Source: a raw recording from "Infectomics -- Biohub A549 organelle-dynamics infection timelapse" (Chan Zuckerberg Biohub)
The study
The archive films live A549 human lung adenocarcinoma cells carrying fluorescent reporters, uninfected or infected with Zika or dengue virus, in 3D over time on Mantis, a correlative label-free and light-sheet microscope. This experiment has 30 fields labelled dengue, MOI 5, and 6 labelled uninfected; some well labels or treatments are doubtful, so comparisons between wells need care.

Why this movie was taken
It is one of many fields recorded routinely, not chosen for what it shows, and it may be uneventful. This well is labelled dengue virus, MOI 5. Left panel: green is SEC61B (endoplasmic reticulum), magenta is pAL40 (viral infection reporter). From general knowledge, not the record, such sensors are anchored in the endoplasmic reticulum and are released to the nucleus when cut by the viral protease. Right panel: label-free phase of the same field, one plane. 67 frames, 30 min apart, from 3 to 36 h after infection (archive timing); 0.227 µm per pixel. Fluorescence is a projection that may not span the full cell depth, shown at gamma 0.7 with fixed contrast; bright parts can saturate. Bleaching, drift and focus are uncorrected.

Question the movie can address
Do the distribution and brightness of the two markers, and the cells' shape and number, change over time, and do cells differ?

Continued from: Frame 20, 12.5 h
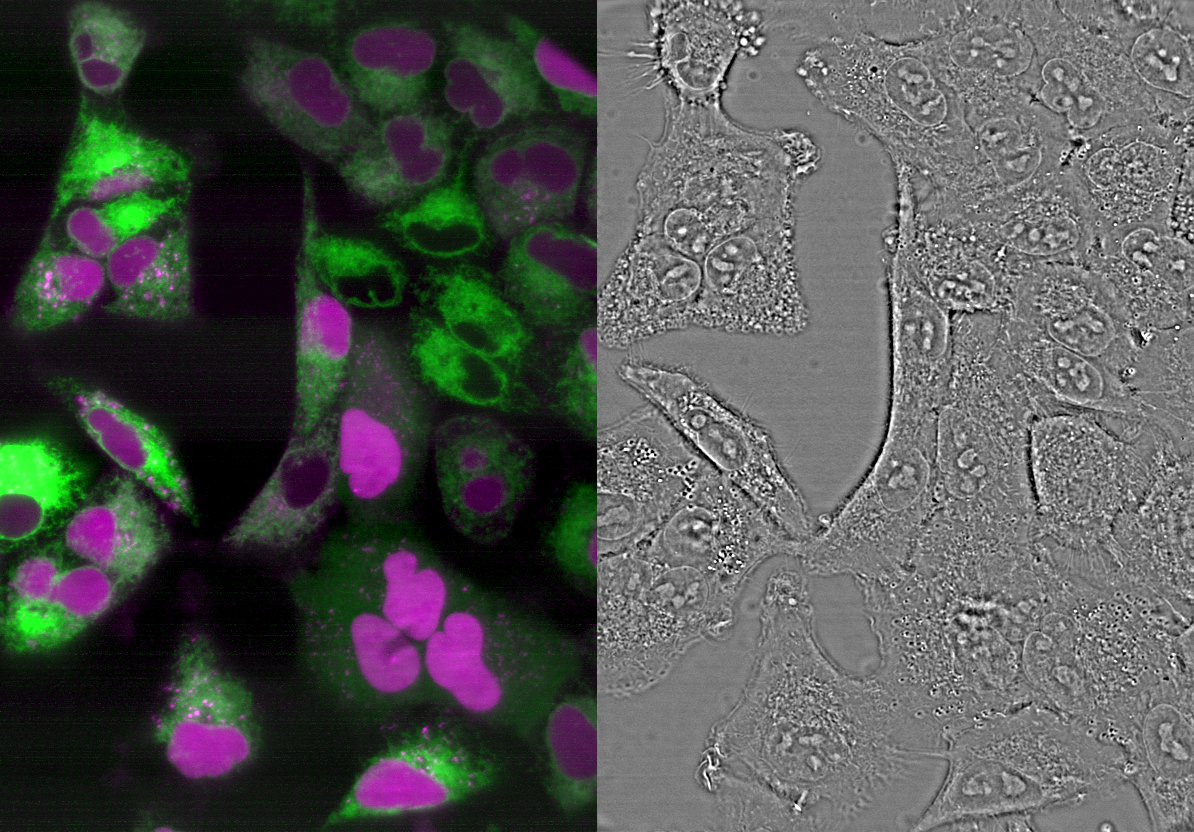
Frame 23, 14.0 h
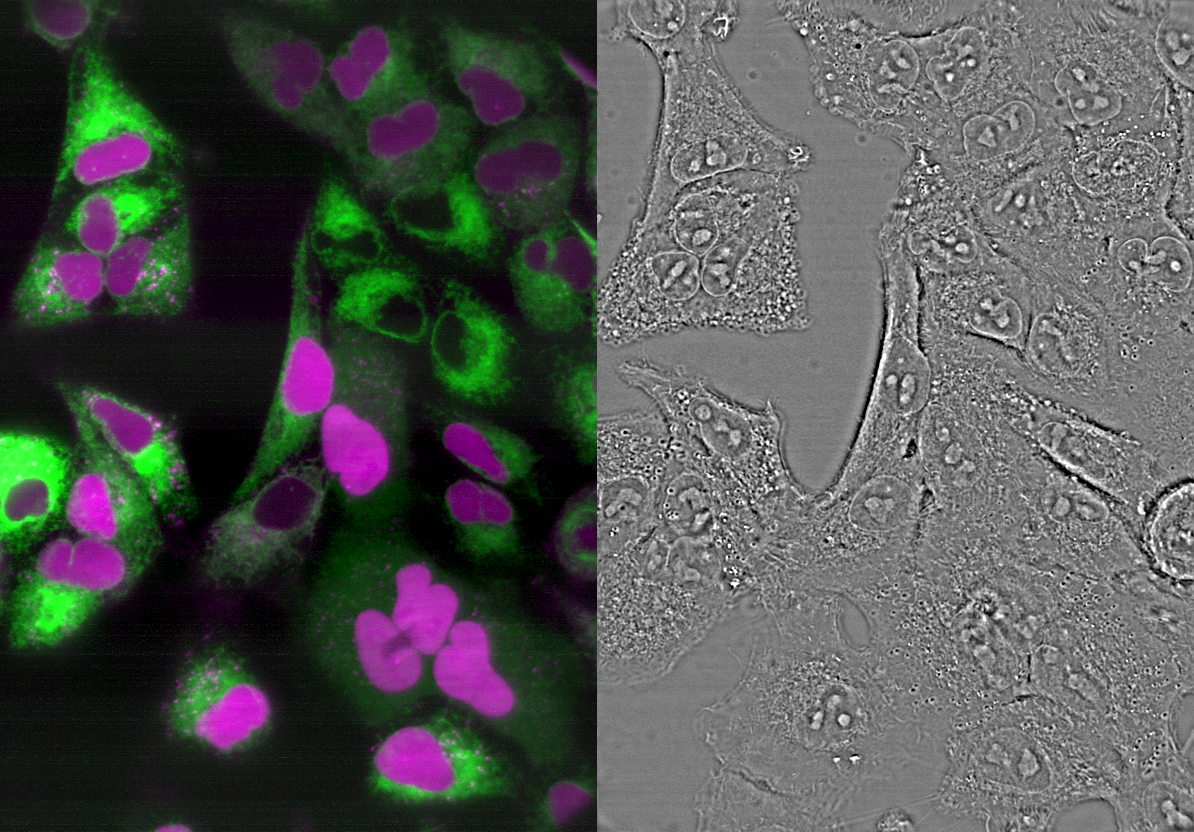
Dividing and releasing pAL40 continue side by side, now in new cells. Beside the released cell above the trio, a low-pAL40 cell with two nuclear profiles divides: by 13 h two refractile daughters replace it, and by 13.5 h they flatten around re-formed nuclei. Their nuclei hold more pAL40 than their cytoplasm, but mixing during mitosis and compaction could explain this without protease.

Release looks stronger in the slender edge cell, whose nucleus brightens steadily without rounding while pAL40 haze fades from its SEC61B-labelled ER. One nucleus in the left cluster also gains signal. The island's uppermost nucleus brightens by 13.5 h and stays bright, although it was poorly resolved at 12.5 h, so depth may contribute. The triangular gap cell still keeps a dark nucleus, and the trio stays steady, supporting unequal timing.

Motility persists: the blebbing cell withdraws almost out of view at 13.5 h and edges back by 14 h, and the lower cells spread to narrow the small hole between them. At 14 h a cell at the field's edge is spherical, probably entering mitosis.

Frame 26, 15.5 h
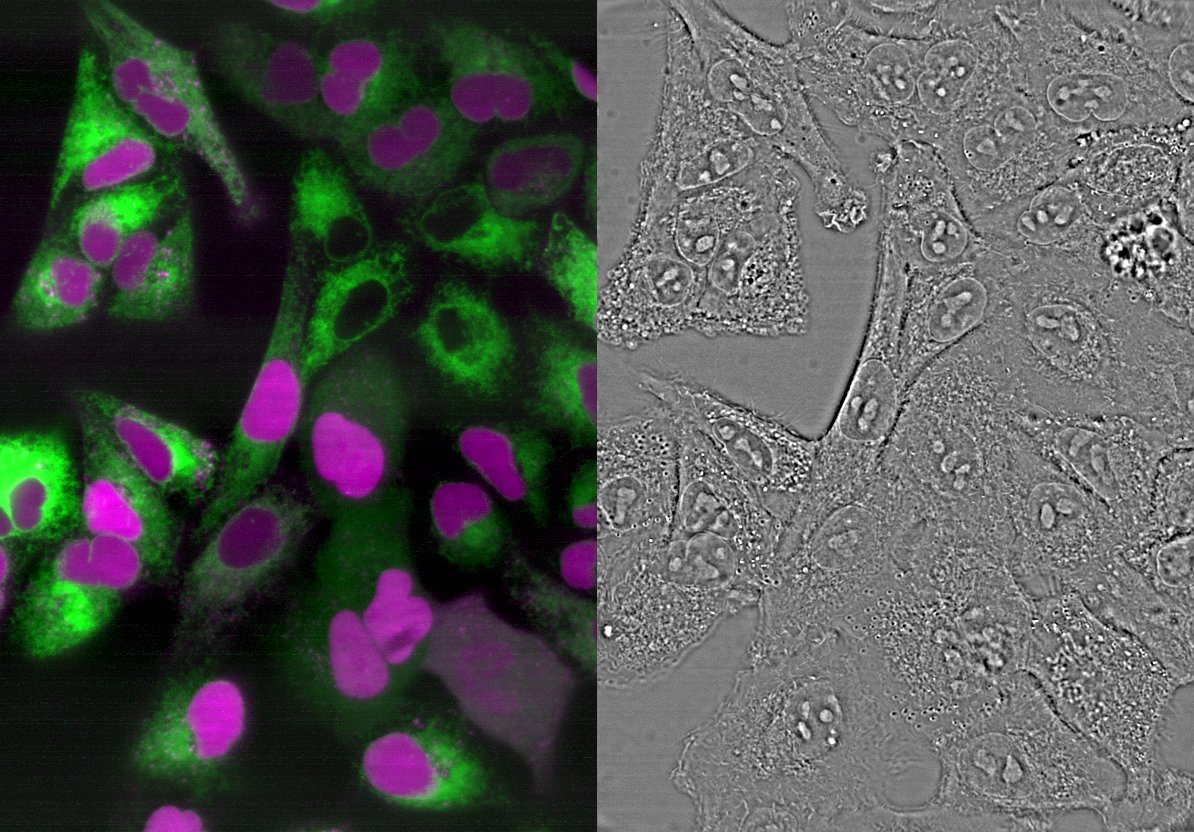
One member of the lower trio abruptly loses the nuclear confinement of its pAL40: its nucleus is intact and bright at 15 h, but by 15.5 h the reporter fills the whole cell. Its nuclear barrier has evidently opened. The cell also contracts to a sharp polygonal outline and phase no longer resolves its nucleus, so this is probably mitotic entry before full rounding, though nuclear rupture in a dying cell is possible. Because the released reporter stays within one outline while the other two nuclei stay labelled, this nucleus has its own cytoplasm, correcting my suggestion that all three might share it.

The daughters formed at 13 h gain nuclear pAL40 as they spread, favouring cleavage over mitotic mixing alone. The spherical edge cell flattens, and two labelled nuclei lie there by 15.5 h, so it probably divided.

Near the upper edge of the sheet, a cell with paired nuclear profiles is replaced by 14.5 h by a refractile, vesiculated mass, probably a death, whose cause is unknown. A pAL40-hazy cell crawls in over the gap behind a ruffled tip.

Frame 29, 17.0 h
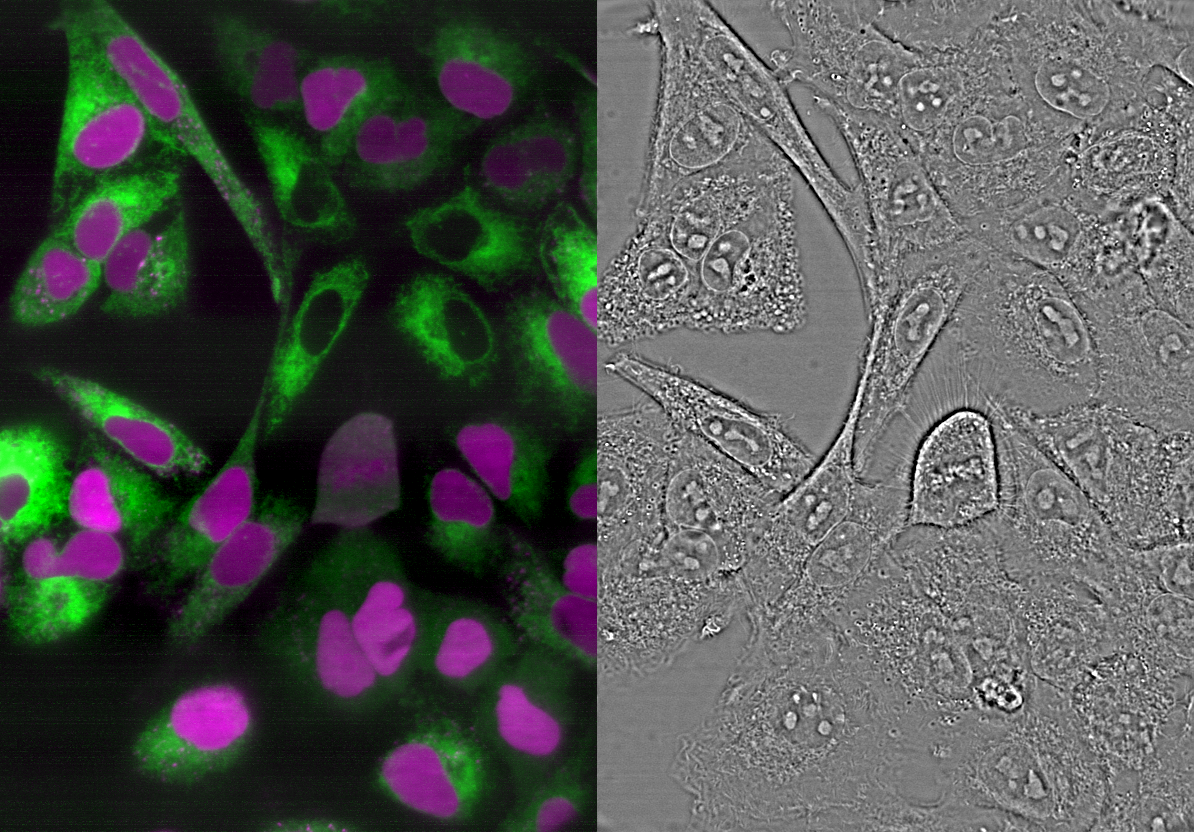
Cells that have already released pAL40 can still divide. The trio member whose nuclear barrier opened was entering mitosis, not rupturing: by 16 h it is contracted around a central pAL40-labelled bar, probably a metaphase plate, and by 16.5 h two daughters replace it. Their nuclei hold most of the reporter while their cytoplasm is nearly clear, so pAL40 is evidently mobile and re-imported soon after the envelopes re-form. Its enrichment on the plate suggests some chromatin binding. The released cell above the trio follows: its nucleus is intact at 16.5 h, but at 17 h pAL40 fills a compact cell around a similar plate, with retraction fibres fanning from its edge.

The formerly triangular gap cell, now spread below the slender edge cell, finally gains nuclear pAL40 over its still hazy ER, probably late release: it responds about 8 h after the trio without dividing. The slender cell's nucleus moves down beside it, trailing a thin process. From above, the cell that crawled over the gap reaches the sheet by 16 h, and its protrusion then narrows into a taut bridge.

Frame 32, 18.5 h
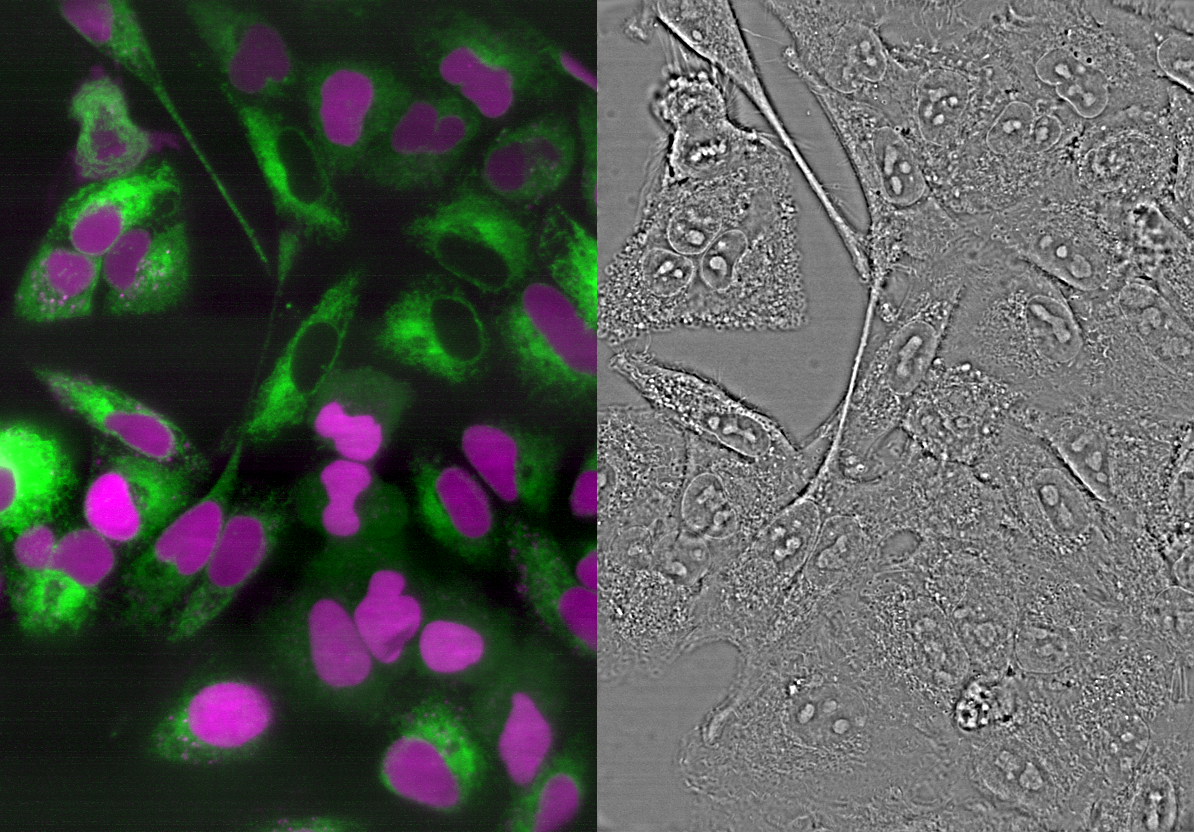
The second released cell completes its division. By 17.5 h two daughters carry crescent-shaped masses of pAL40-labelled chromatin while reporter still hazes their cytoplasm; by 18 h the nuclei are bright and the cytoplasm nearly clear. Re-import after the envelopes re-form would explain this, repeating the trio member's sequence. By 18.5 h the daughters have flattened, with lobed nuclei.

The island's uppermost cell now loses its nuclear barrier. Its bright nucleus dims at 18 h as pAL40 spreads into the thin, ER-poor margin, so the escaping reporter is probably soluble. By 18.5 h the cell has contracted, SEC61B rings a cleared centre, and phase shows a bar-like body there. This suggests early mitosis, but its blebbing upper edge leaves cell death possible.

The bridging cell hauls its body and nucleus upward, drawing its process into a taut, still attached strand. Low-pAL40 cells keep dark nuclei, which cannot rule out infection.

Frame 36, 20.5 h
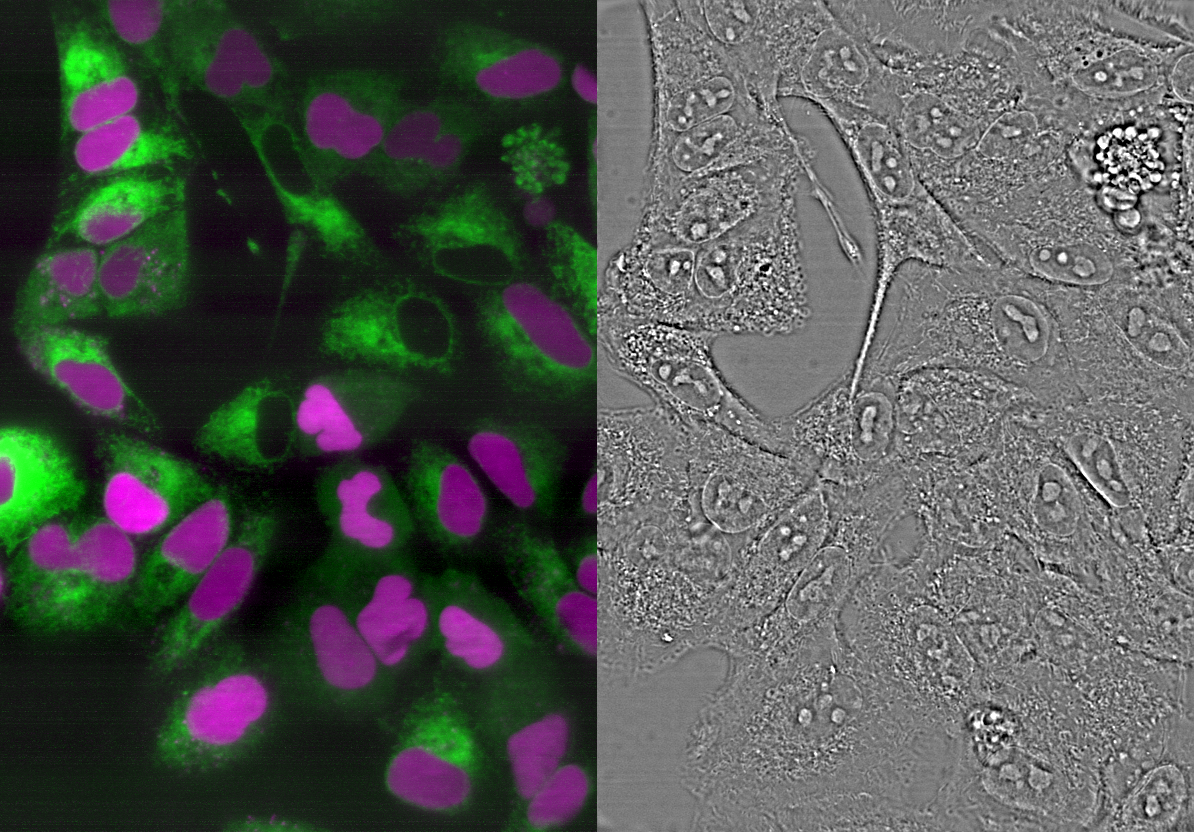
The island's uppermost cell completed mitosis, resolving the division-or-death question at 18.5 h. By 19 h two daughters have SEC61B-rich cytoplasm and pAL40-bright nuclei, and they then flatten until their nuclei nearly touch. The fast nuclear recovery again fits re-import of a soluble, already released sensor. The two island cells below keep puncta and dimmer nuclei, so release there still looks partial.

Near the earlier corpse, a cell with weak nuclear pAL40 dies abruptly. Its nucleus is intact at 20 h, but by 20.5 h a grape-like cluster of refractile, SEC61B-containing blebs replaces it, beside a small pAL40 body that may be a nuclear fragment. The blebbing suggests apoptosis; whether dengue caused it is unclear, since strongly released cells survive.

The bridging cell's process lets go at its tip and thins, its SEC61B breaking into isolated fragments, as if ER were stranded during retraction. Below, the tapered edge cell reaches the island by 20 h, re-forming a concave, probably tensed margin.

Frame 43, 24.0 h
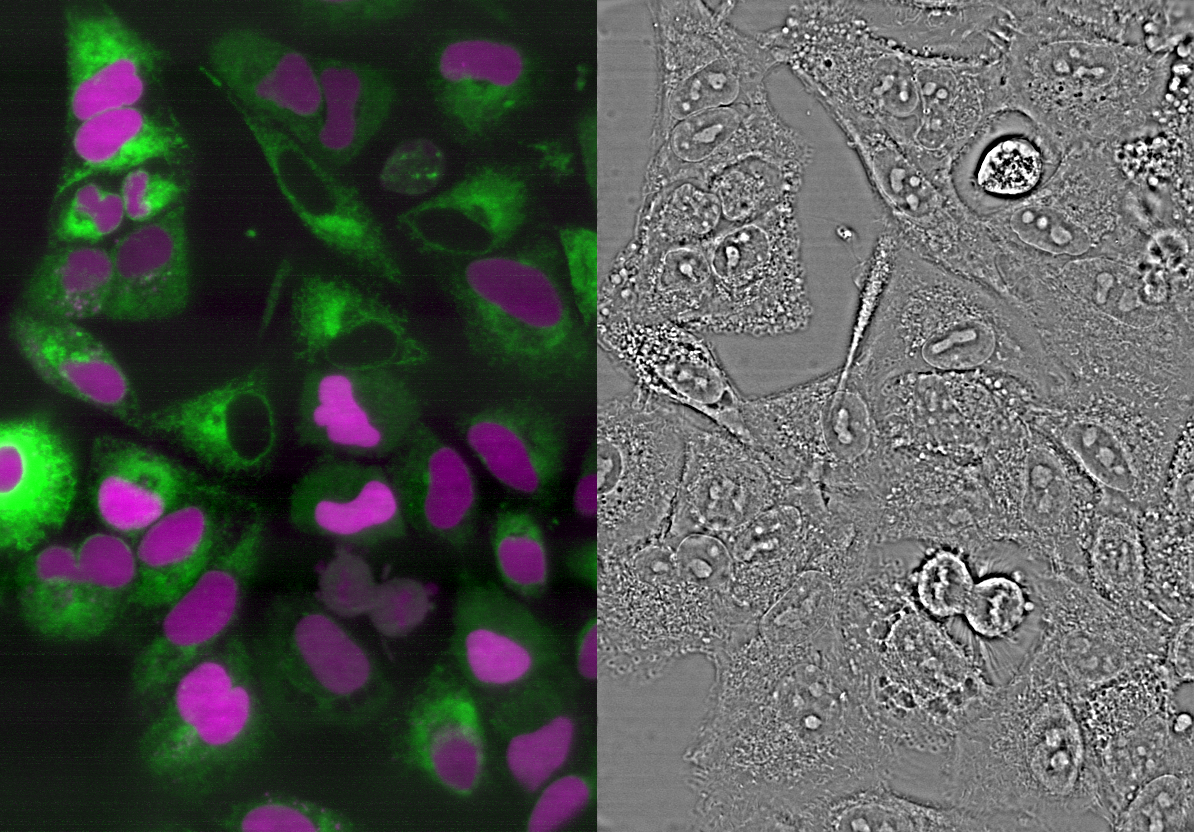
Infected-looking cells keep cycling after releasing pAL40. Another nucleus of the lower group is lobed but intact at 23 h; by 23.5 h its reporter floods a contracted cell around a central plate, and by 24 h two round daughters are separating, anchored by probable retraction fibres. pAL40 remains diffuse with only slight enrichment over their chromatin, as expected before the envelopes seal. The island cell below the earlier daughters also divides: it rounds and loses its labelled nucleus by 23 h, and by 24 h two crescent nuclei carry pAL40. A small cell at the opposite edge respreads after paired rounded bodies appear at 23 h, probably a further division.

Damage spreads alongside. At the field's edge a labelled nucleus shrinks and refractile, SEC61B-containing blebs replace it by 21.5 h, probably a death in a released cell. A weakly labelled neighbour of the earlier corpses blebs by 22.5 h and is a smoother sphere by 24 h, suggesting apoptosis. The tapered edge cell fills with vacuoles from about 21.5 h, and the last undivided member of the trio rings its nucleus with larger ones by 22.5 h as its nuclear pAL40 fades. Cells without nuclear pAL40 keep dark, SEC61B-rimmed nuclei.

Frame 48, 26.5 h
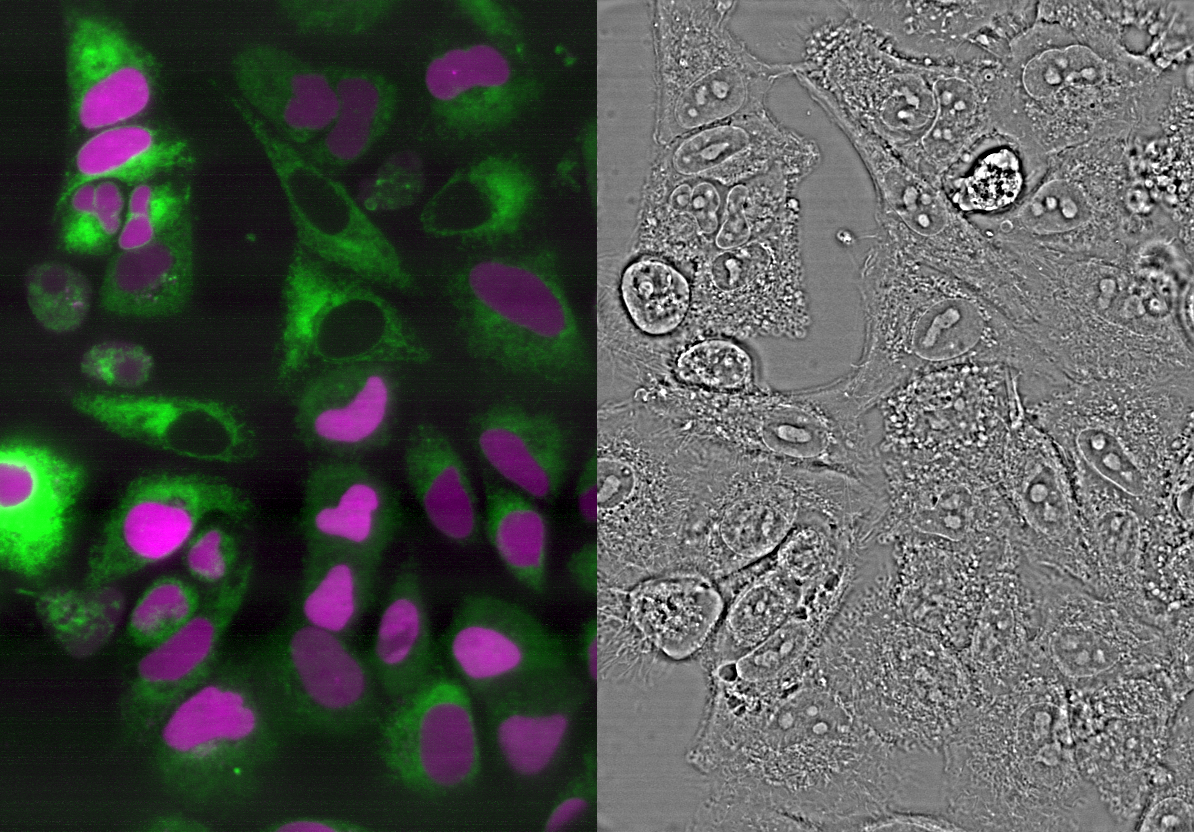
Cells that have released pAL40 now die as well as divide. Between 24.5 and 25 h, three cells with labelled nuclei collapse: a partly released island cell, the vacuole-filled tapered cell below it, and the paired-nucleus cell in the left cluster. The first two bleb, then become smooth and swollen by 26 h; the third contracts into a lobed body and never re-forms labelled nuclei. Their nuclear pAL40 is lost or fades while SEC61B persists in patches. Failing membranes could leak soluble reporter but hold back the membrane protein, suggesting lytic death or apoptosis ending in lysis. Dengue is a plausible cause, but the brightest nuclei remain intact. Vacuoles do not seal a cell's fate: those around the undivided trio nucleus have largely gone by 25 h.

Beside the lobed corpse, the former slender edge cell rounds at 25.5 h, splits by 26 h and regains nuclear pAL40 by 26.5 h. The long strand crossing the gap, probably its old trailing process, is gone as it rounds, as expected when mitotic cells loosen their attachments. The pair separating at 24 h had regained nuclear pAL40 by 24.5 h. Two low-pAL40 cells spread along the gap, one into the space left by the corpses.

